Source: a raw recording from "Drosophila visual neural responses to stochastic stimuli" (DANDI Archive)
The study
The authors altered ion channel expression in single cell types of the Drosophila motion-detection circuit and asked how the timing of excitatory and inhibitory inputs relates to the speed tuning of motion detection. Direction-selective T4 cells (light edges) receive excitation from Mi1 and Tm3 and inhibition from Mi4 and the amacrine cell CT1.

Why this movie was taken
It is one of many recordings of neural activity during visual stimulation, here from a female control fly with no manipulation listed (Tm3_GC6f). Tm3 neurons in the optic lobe of the living fly carry GCaMP6f, which brightens as calcium rises, imaged by two-photon microscopy (930 nm excitation). There is one grey fluorescence panel. The clip is an excerpt (raw frames 8901-9680 of 11369), with 4 raw frames averaged per movie frame: 195 frames, about 0.31 s apart, 0 to 59.69 s from the clip's start, assuming the stated 13 Hz (the series header says 3 Hz, taken to be an error). Averaging hides faster changes. Contrast is fixed, with 1 px smoothing and 2x enlargement. Stored frames appear already motion-corrected, which can leave black margins and jumps; bleaching is uncorrected. Stripes or uniform flicker are probably stray stimulus light. What was shown during the clip, and the scale, are not recorded; the picture may be rotated or mirrored. The excerpt was not chosen for its content and may be uneventful.

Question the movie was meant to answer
How does calcium in unmanipulated Tm3 neurons vary over time during a visual stimulation session?

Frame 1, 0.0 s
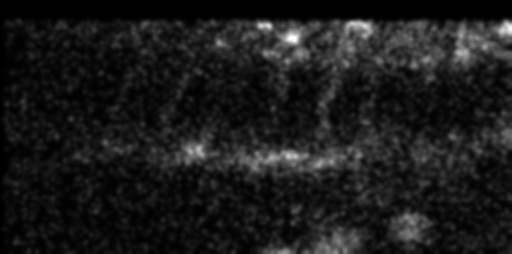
Tm3 neurons are columnar ON cells of the fly's optic lobe. From other work, each has its cell body outside the medulla, input arbors in layers M1 and M5, and a neurite running inward to a second arbor around M9-M10, where it excites T4 dendrites, before the axon continues to the lobula (PMC6845231, PMC4496578). Light reduces glutamate release from L1. Glutamate- and GABA-gated chloride channels together impose the inhibition that is then relieved, so Tm3 depolarizes and its calcium rises (PMC6845231); its acetylcholine release helps drive T4. Each Tm3 pools L1 input from several neighbouring columns (PMC4496578), so adjacent cells should share much of their signal.

Here thin, roughly parallel Tm3 neurites cross a dim zone between a broad, patchy band of arbors and a narrower one, as expected for repeated columns spanning layers with few branches. The narrow band is probably the proximal M9-M10 level and the broad one M5 or more outer layers, though the orientation is unrecorded. The rounded patches beyond the narrow band could be lobula terminals or cell bodies.

GCaMP6f signal is now strongest in a few spots of the broad band and along the middle of the narrow one, while the connecting neurites are faint. One frame cannot separate raised calcium from dense membrane or high reporter expression, so this is only a baseline.

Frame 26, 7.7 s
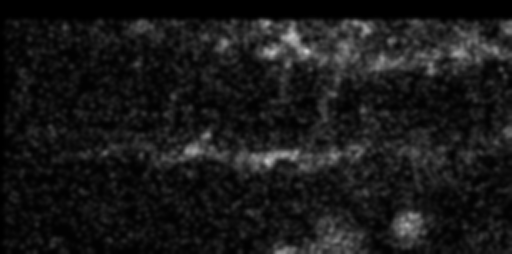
The Tm3 arbors in the narrow, probably proximal band hold raised calcium for about four seconds, then lose it. Their signal is high from about 1 to 2 s, peaks briefly at 4.0 s, falls to roughly half of that by 6.5 s across the central segments, and partly returns at 7.7 s. Over the first 3 s the dark tissue away from the arbors also flickers, probably from stray stimulus light, and then becomes steady. Many neighbouring columns may therefore have been depolarized together while brightness was changing and relaxed once it stopped, but one such stretch cannot establish the link.

The compact rounded structure varies without halving, which argues against a general loss of excitation light or indicator. The broad band's inner margin stays visible at 6.5 s and is sharper at 7.7 s, while its outer spots have dimmed. Compartments of Tm3 may differ in calcium, but the neurites' changing outlines suggest that small tissue movements also bring different membrane into focus, so a focus shift remains an alternative for part of the fall.

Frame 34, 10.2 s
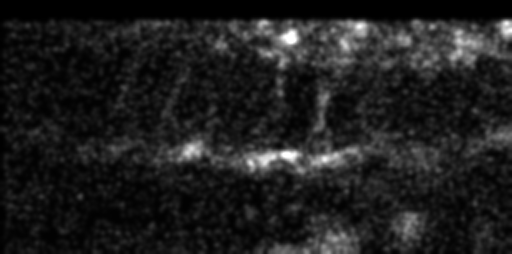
Tm3 neurons probably undergo a brief calcium rise at the end of this interval, shared by several columns. From about 8.3 s the dark tissue starts to flicker again, so the visual stimulus has probably resumed. The narrow-band arbors are weak at 8.9 s, just as that stray light is dimmest, partly recover over 9.2-9.8 s, then brighten by about a quarter at 10.2 s in at least three neighbouring segments. A spot in the broad band and the neurites crossing between the bands brighten with them. Following the light down and back up is what an ON cell should do, as darkness restores L1's inhibition and light lifts it, and GCaMP6f is fast enough to report such changes within a frame or two.

The rounded structures do not brighten, which argues against a laser increase. If they are cell bodies, this is expected, since fly somata often show weak calcium signals.

Motion still competes: the neurites are also sharper at 10.2 s, and a steadier or better-focused moment would concentrate light from thin processes.

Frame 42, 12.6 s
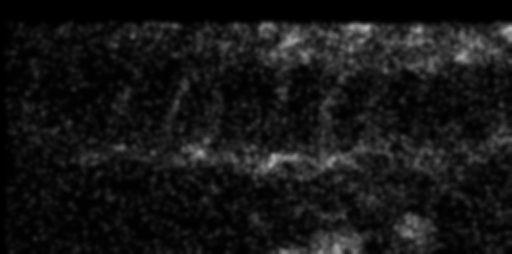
The Tm3 arbors in the narrow band lose the calcium gained at 10.2 s quickly, regain it, and lose it again while the stray stimulus light keeps flickering. Their central segments fall by about a third by 10.8 s, recover over 11.1-12.0 s to nearly the 10.2 s level, with the neighbouring segment slightly above it, then fall by roughly 40% by 12.6 s. Swings of a few hundred milliseconds suit GCaMP6f reporting Tm3 depolarizations as brightness changes, without any slow clearance of calcium.

The drop at 12.6 s coincides with the dimmest stray light of this interval, as expected if darkness restores L1's inhibition of Tm3. It is not pure calcium, though: the narrow band thins, the bright spot in the broad band fades and the two central neurites weaken, yet a neurite farther along the row becomes clearer, and the compact rounded structure dims by about a fifth. The tissue probably shifted as well.

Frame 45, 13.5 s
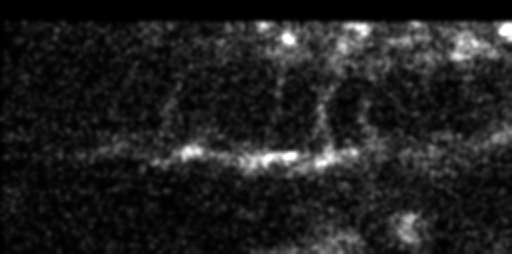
Tm3 neurons probably undergo another shared calcium rise, little more than a second after the previous peak at 12.0 s. The narrow-band arbors are only slightly stronger at 12.9 s, brighter at 13.2 s and about twice their 12.6 s level at 13.5 s, when at least three segments, the central neurites and compact spots in the broad band are all raised. The stray light's flicker has stopped and its level has come back up from the dark moment at 12.6 s. That increment in light could lift L1's inhibition over a wide area and depolarize Tm3 throughout its length, although a response to the end of the stimulus is equally possible.

The plane also seems to move back. The broad-band spot re-forms as a compact body by 13.2 s, the neurite that became clearer at 12.6 s is fainter again at 13.5 s, and both rounded structures brighten, so refocusing or slightly stronger excitation explains part of the recovery. From 13.2 to 13.5 s, however, the arbors keep their layout and gain about twice as much as the compact rounded structure, which favours calcium for that last step.

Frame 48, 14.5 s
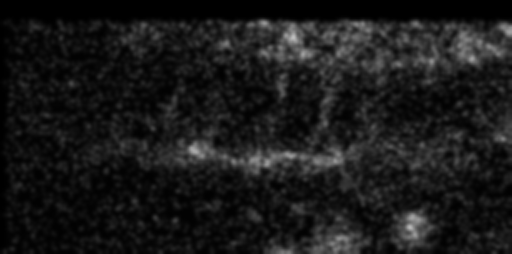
The Tm3 neurons probably lose the calcium gained at 13.5 s within about a second. The narrow-band arbors are nearly as bright at 13.8 s, with the central segments slightly dimmer and the neighbouring one slightly brighter, even though the neurites above them are at their sharpest. One neurite appears to fork just before the band, which could be the start of its terminal arbor or two neurites crossing. The arbors then drop to about 60% of their 13.5 s level by 14.5 s, in several columns at once. The stray light stays steady, so Tm3 is probably relaxing to its resting level with no stimulus driving it.

The compact rounded structure is slightly brighter at 14.2 s, when the arbors have already dimmed, and only a little dimmer at 14.5 s, ruling against a general light loss. Some movement remains: at 14.2 s the arbors and neurites blur, and by 14.5 s the band is thin and continuous, the broad-band spot has broken up and the neurite at the row's end has faded.

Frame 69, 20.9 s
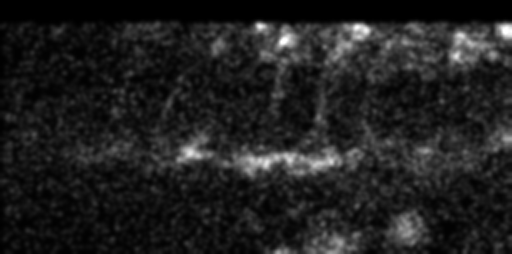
The Tm3 neurons pass through about three seconds of low calcium under steady stray light, then become active again when that light begins to flicker. The narrow-band arbors stay low from about 15 to 17.8 s. At 18.2 s the stray light jumps and the arbors brighten together by nearly half, fall back by 18.8 s as the light dims, and climb with swings to a shared peak at 20.6-20.9 s. Compact spots in the broad band become intense then, while the compact rounded structure is no brighter than at 14.5 s. This is how ON cells should follow light, as L1's inhibition lifts and returns over a wide area.

The flicker's start, and the activity with it, comes about 10 s after the previous start at 8.3 s, so a repeated stimulus is likely.

Focus still contributes. The broad band's inner margin sharpens into a line at 16.6-17.8 s, then fades as the outer spots appear. The margin is still bright at 18.2-18.5 s, though, so the first rise does not need a plane shift. A central neurite splits near the narrow band at 19.7 s, supporting a terminal branch, though crossing neurites remain possible.

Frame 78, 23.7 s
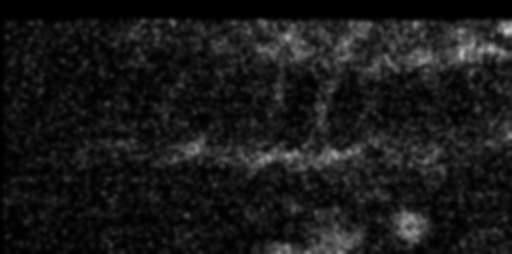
The Tm3 neurons go through another fast fall and two shared rises before the stimulus seems to end. The narrow-band arbors hold their 20.9 s level one frame longer, drop by about a quarter at 21.5-21.8 s, and return to nearly the same peak at 22.2 s and again at 22.8 s. Stray light is at its brightest at 20.9 and 22.8 s, and the spots in the broad band rise and fall with the arbors, as expected of ON cells depolarizing when L1's inhibition lifts. The compact rounded structure does not follow and is dimmest at 22.8 s, so extra excitation light is unlikely. After about 23 s the stray light steadies and the arbors fall to roughly 60% of the peak by 23.7 s.

The central neurites remain clear at 23.4 s while the arbors have dimmed, which favours real calcium loss. Movement continues: the neurite beyond the central pair appears in the dim frames at 21.5 and 23.4 s and almost vanishes at 22.8 s, and by 23.7 s the broad band's spots give way to an inner margin, so the plane probably adds to the fall.

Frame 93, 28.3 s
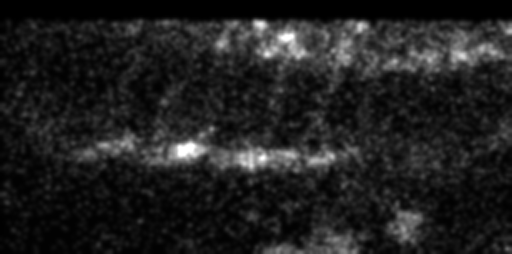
The Tm3 neurons stay at low calcium for about four seconds of steady stray light, then undergo the clearest shared rise so far. From 23.7 to 27.4 s the narrow-band arbors only flicker weakly. They climb slightly at 27.7-28.0 s and brighten sharply at 28.3 s across the central segments, their neighbour and a farther segment that had been barely visible, while spots in the broad band intensify too. The neighbour gains most, nearly doubling, so columns are not recruited equally. The stray light starts to flicker again at this moment, about 10 s after its previous start, so a visual response is likely: L1's inhibition lifting over a wide area.

Refocusing explains this poorly. The broad band's inner margin, the mark of the low-signal position, is at its brightest at 28.3 s instead of giving way to the spots. The arbors keep nearly their 27.7 s places, the central neurites get fainter instead of sharper, and the rounded structures hardly change. Calcium channels concentrated in the arbors could explain why these outshine the neurites.

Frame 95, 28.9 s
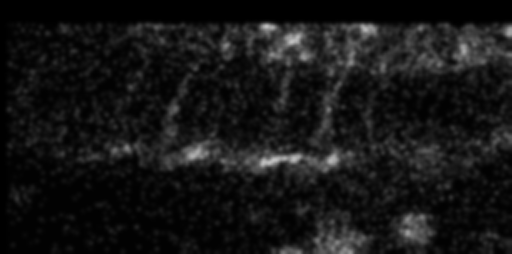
The Tm3 neurons probably lose much of the calcium gained at 28.3 s, and the arbors do not all fall equally. By 28.6 s the brightest narrow-band segment, its central neighbours and the broad-band spots are all dimmer in nearly the same layout. By 28.9 s the brightest segment is at half its peak and the central ones at about two thirds. Stray light drops sharply at 28.9 s to one of its lowest levels, so renewed inhibition in darkness would suit this last step. A fall within a few hundred milliseconds is expected of GCaMP6f after a brief depolarization.

Movement adds to it. At 28.9 s a central segment has tightened into a bright thin strand, several neurites are sharply resolved and the broad band's inner margin has faded. Unequal calcium clearance among columns cannot explain those outlines, so the plane has shifted or the tissue has steadied. The rounded structures persist, arguing against light loss.

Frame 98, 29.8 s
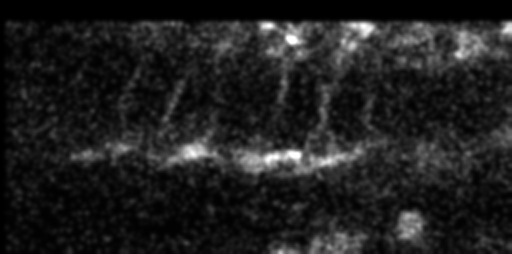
The Tm3 neurons probably regain calcium together within about 0.6 s, following the 28.3 s rise by little more than a second. The central narrow-band arbors broaden at 29.2 s and, with the neighbouring segment, are clearly brighter by 29.5 s, when a spot in the broad band also becomes intense. Stray light has returned from its dark moment at 28.9 s, so L1's inhibition lifting again would recruit several columns this way. At 29.2 s the arbors have already risen by about a third while the compact rounded structure is unchanged, which favours calcium for that step.

By 29.5-29.8 s the rounded structure brightens too, by about a third, against a gain of nearly two thirds in the arbors. Several neurites sharpen and the signal extends through weaker segments at both ends, so this later spread may owe more to a steadier plane than to newly recruited columns.

A central neurite reaches the narrow band along one side at 29.2 s, the other at 29.5 s and both at 29.8 s. This strengthens the case for a terminal fork sampled at shifting depths, although two overlapping neurites remain possible.

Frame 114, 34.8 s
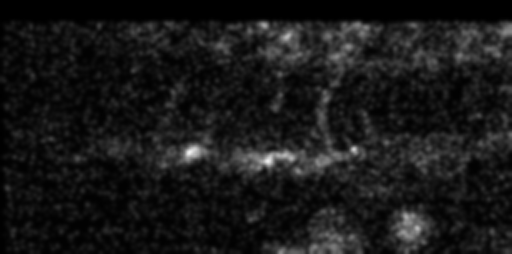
The Tm3 neurons hold raised calcium for about four seconds while the stray light flickers, then lose it in both layers once the light is steady. The central narrow-band arbors and the broad-band spots stay bright with swings, peaking near 32.0 and 33.5 s, while the weaker segments at the row's far end fade from about 31.4 s. From other work, Tm3 responds transiently to a light step (PMC6845231), so a plateau this long suggests repeated depolarizations by a changing stimulus. The 33.5 s peak comes within about a second of the flicker's end and is strongest in the segment below the forked neurite.

The arbors drop within one frame by 33.8 s and keep falling, probably because nothing now relieves L1's inhibition. By 34.8 s the broad-band spots have nearly dissolved, though one neighbouring segment remains compact and bright, so the loss is uneven.

The compact rounded structure also brightens during the plateau, most at 33.2 s, and stays bright at 33.8 s as the arbors drop, so depth or excitation contributes to the plateau but not to that fall. At 30.8 and 33.5 s a central neurite splits into two branches that both reach the narrow band, good evidence for a terminal fork.

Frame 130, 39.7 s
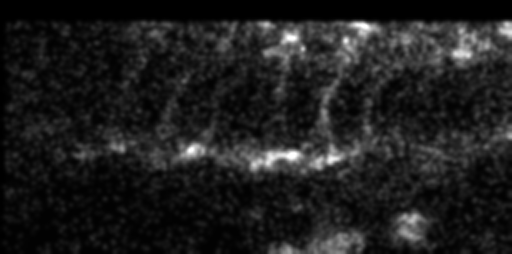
The Tm3 neurons spend about two seconds at low calcium under steady stray light, then recover more slowly than in the 28.3 s rise. The narrow-band arbors are already much dimmer at 35.7 s, lowest around 36.3-37.8 s, partly restored at 38.2 s and brightest at 39.7 s. The stray light starts to vary again from about 38.2 s, roughly 10 s after its previous start, so the recovery is probably a response to a repeated stimulus. At 38.2 s the arbors have regained signal while the neurites are still faint and the broad band's inner margin remains visible, so this early step favours calcium entry as L1's inhibition lifts over refocusing alone.

By 39.7 s compact spots replace that margin and neurites in at least five columns become clear. Calcium spreading through whole cells would brighten them, but their sharper outlines also point to a shifted or steadier plane. The compact rounded structure barely brightens, arguing against extra light.

The inner margin accompanies the low-signal stretches, which suggests the tissue repeatedly returns to one position between stimuli. At 38.8 s a central neurite splays just before the arbors, again consistent with a terminal fork.

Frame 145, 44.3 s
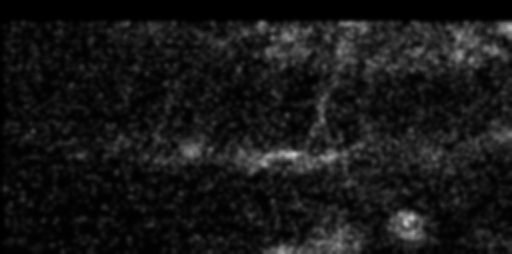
The Tm3 neurons hold raised calcium while the stray light flickers, with swings, then lose it as the flicker ends. The narrow-band arbors are high near 40.0 s, dip by 40.9-41.2 s, and peak again at 41.8 and 42.5 s. Between 42.5 and 43.4 s they fall by about a third across the central segments and their neighbour. Stray light drops at 43.1 s and is steady afterward, so the stimulus has probably ended and L1's inhibition returned. The central segments recover briefly at 43.7 s, but by 44.3 s the arbors are lower still, the broad-band spots have dissolved and most neurites have faded.

The compact rounded structure keeps its brightness through the fall, arguing against light loss. At 41.2 and 44.3 s one central neurite divides into two branches with nearly the same shape, so that column is probably sampled at a similar depth both times. Its arbors are weaker at the second time, which favours falling calcium there. The neighbouring neurites' fading shows that some movement remains.

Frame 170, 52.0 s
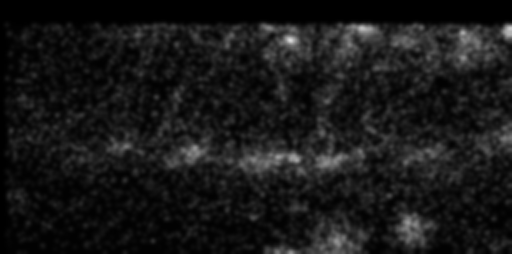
The Tm3 neurons stay at low calcium for about four seconds of steady stray light, rise together from 48.3 s, then decline over the next 2-3 s. The first step, at 48.3 s, lifts the narrow-band arbors by a third or more and falls back one frame later; a larger rise follows at 49.5 s, when the central arbors, their neighbour and compact spots in the broad band are all bright. The flicker resumes at about 48.3 s, again roughly 10 s after its previous start, and is bright at 49.5 s, so L1's inhibition lifting during a repeated stimulus is a likely cause. The compact rounded structure is no brighter at 49.5 s, so extra excitation light is unlikely.

The broad band's inner margin is still bright at 48.3 s, so that step does not need a plane shift. It gives way to the outer spots as the arbors brighten further, so focus may add to the 49.5 s rise.

At 50.8 s the arbors are weaker while two central neurites remain clear, and at 52.0 s they are weaker still though a compact broad-band spot persists. Flicker continues through this decline, so Tm3 may be adapting or receiving dimmer light.

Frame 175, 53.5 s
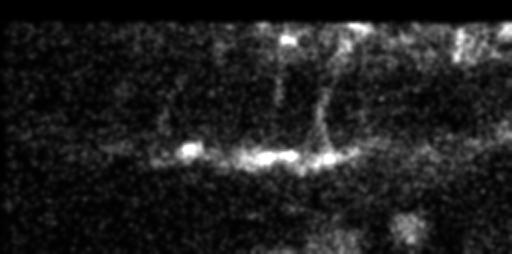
The Tm3 neurons undergo their largest shared calcium rise so far, starting as the stimulus seems to end. The narrow-band arbors are weak at 52.6 s, the darkest moment for stray light in the whole minute, start up at 52.9 s, then brighten in two large steps to nearly three times that level by 53.5 s across the central segments and their neighbour. Broad-band spots intensify too, and one central neurite brightens along most of its length. The stray light has returned to a steady middle level, so L1's inhibition lifting at that increment would depolarize whole Tm3 cells this way; a response to the stimulus ending is the alternative.

Refocusing explains only part of it. At 52.9 s that neurite was already sharp while its arbors were dim, and a compact broad-band spot was already in place. The compact rounded structure also brightens from a low at 52.6 s, but by about half, so a change in depth or excitation contributes some of the gain. An outlying segment seen at 52.6 s and neurites near it fade as the centre brightens, unless those columns were simply not recruited.

The central neurite widens into the arbors at 53.5 s, consistent with the terminal fork.

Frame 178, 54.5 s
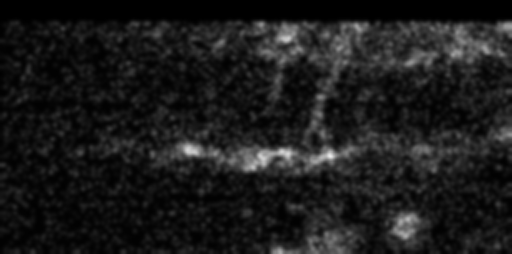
The Tm3 neurons reach their highest calcium at 53.8 s and then lose much of it, completing the most convincing shared rise and fall so far. The narrow-band arbors gain slightly from 53.5 to 53.8 s, then dim in two steps to about 60% of the peak by 54.5 s, with the central segments and their neighbour staying in nearly the same places. A fall within about 0.6 s suits GCaMP6f after a brief depolarization. The stray light is now steady, so the neurons are probably relaxing after the stimulus, with L1's inhibition back in force.

The terminal fork offers a depth check: the central neurite shows two branches reaching the arbors at both 53.8 and 54.5 s, yet those arbors are much weaker the second time. The compact rounded structure dims by only about a tenth, arguing against light loss as the main cause.

A broad-band spot stays bright at 54.2 s and fades only by 54.5 s. Calcium may clear more slowly there, but part of the broad band's inner margin is returning, so a small plane shift probably contributes to that last step.

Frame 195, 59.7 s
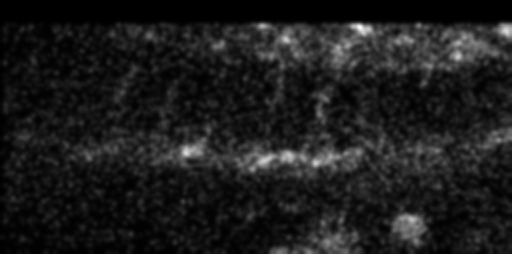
The Tm3 neurons lose the rest of their calcium over about two seconds, stay low under steady stray light, then rise together once more before the clip ends. At 55.4 s the central neurite still shows its two-branched fork while the arbors beneath it have weakened since 54.5 s, so calcium probably keeps falling at that depth. By 56.3 s arbors and neurites are both faint, and the arbors stay low through 58.2 s.

By 58.8 s the central narrow-band segments and their neighbour have brightened by about half, just as the stray light flickers up again, roughly 10 s after its previous start. The compact rounded structure barely changes, arguing against extra excitation. New outer spots replace the broad band's inner margin, so a plane shift probably contributes. At 59.7 s the central neurite is reduced to a short, bent piece, yet the arbors remain raised, which favours some real calcium.

Across the minute, Tm3 columns are more active in six stretches of flickering stray light, spaced about 10 s apart, than in the steady gaps between. This remains about a third higher when frames with similar tissue position are compared, so the activity is probably driven by the stimulus, with movement adding to it.

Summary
Light relieves the inhibition that L1's glutamate, together with GABA, imposes on Tm3 neurons; they depolarize, and their acetylcholine excites T4. This is known from other work (PMC6845231, PMC5435463). Here GCaMP6f reports calcium in two Tm3 arbor levels, a broad band (possibly M5 or more outer layers) and a narrow one (probably M9-M10), joined by thin neurites.

Tm3 calcium alternated with a period of about 10 s. The dark tissue flickered, probably with stray stimulus light, at about 0-3, 8.3-13, 18.2-23, 28.3-33, 38.2-43 and 48.3-53 s and again from about 58.5 s, and was steady in between. Arbors in several columns, the broad-band spots and the neurites were active during flicker and low late in each steady gap, near 6.5, 17.5, 24, 37, 46 and 57 s. Within the flicker the arbors followed the stray light within a frame or two, dimming in dark moments such as 8.9, 12.6, 28.9 and 52.6 s. Brief peaks came within about a second or so of the flicker's end at 4.0, 13.5, 33.5 and 53.8 s, the last being the strongest of the minute.

Tissue movement recurred, changing neurite outlines and the broad band's inner margin, which was clearer in the gaps. It adds to the rises but does not explain them: arbors remained about a third brighter during stimulation among frames with similar position.

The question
The movie largely answers this. Tm3 calcium in this control fly rose and fell with a repeated stimulus, about 5 s on and 5 s off, with fast swings inside each on-period and no steady trend across the minute. Two other control flies show the same roughly 10 s alternation more cleanly. The start of a response is seen best at 28.3 s, when the arbors brightened while the broad band's inner margin was still in its low-signal position. The largest rise and fall is at 52.6-54.5 s; the fork stayed visible at 53.8 and 54.5 s while its arbors dimmed. The stimulus pattern itself is unrecorded and four raw frames were averaged, so the movie cannot give response latency or speed tuning.

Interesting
1. One central neurite divides just before the narrow band in many frames (30.8, 33.5, 44.3, 53.8 s), and both branches stand out when the whole minute is averaged. It is a stable structure, probably a Tm3 terminal fork widening its output to T4, though two overlapping neurites are possible. Sparse labelling with a z-stack, or comparison with the connectome, would decide.

2. The tissue seems to sit at a slightly different depth during the stimulus, since the broad band's inner margin is fainter then; no arbor layer reversed like this in the two other controls. The fly may move when it sees the stimulus, which I think likelier than a Tm3 sublayer of opposite sign. Imaging a calcium-insensitive red marker in the same cells while filming the legs would separate these.

3. Calcium often peaked just after the stimulus ended (4.0, 13.5, 33.5, 53.8 s), yet only weakly after the periods ending near 23 and 43 s. The last moments of a stimulus are sometimes dark (12.6, 52.6 s), so the return to steady light may act as an ON step; a rebound from inhibition is another possibility. My confidence is low. Presenting the same stimulus with dark and bright endings, alongside voltage imaging, would test this.

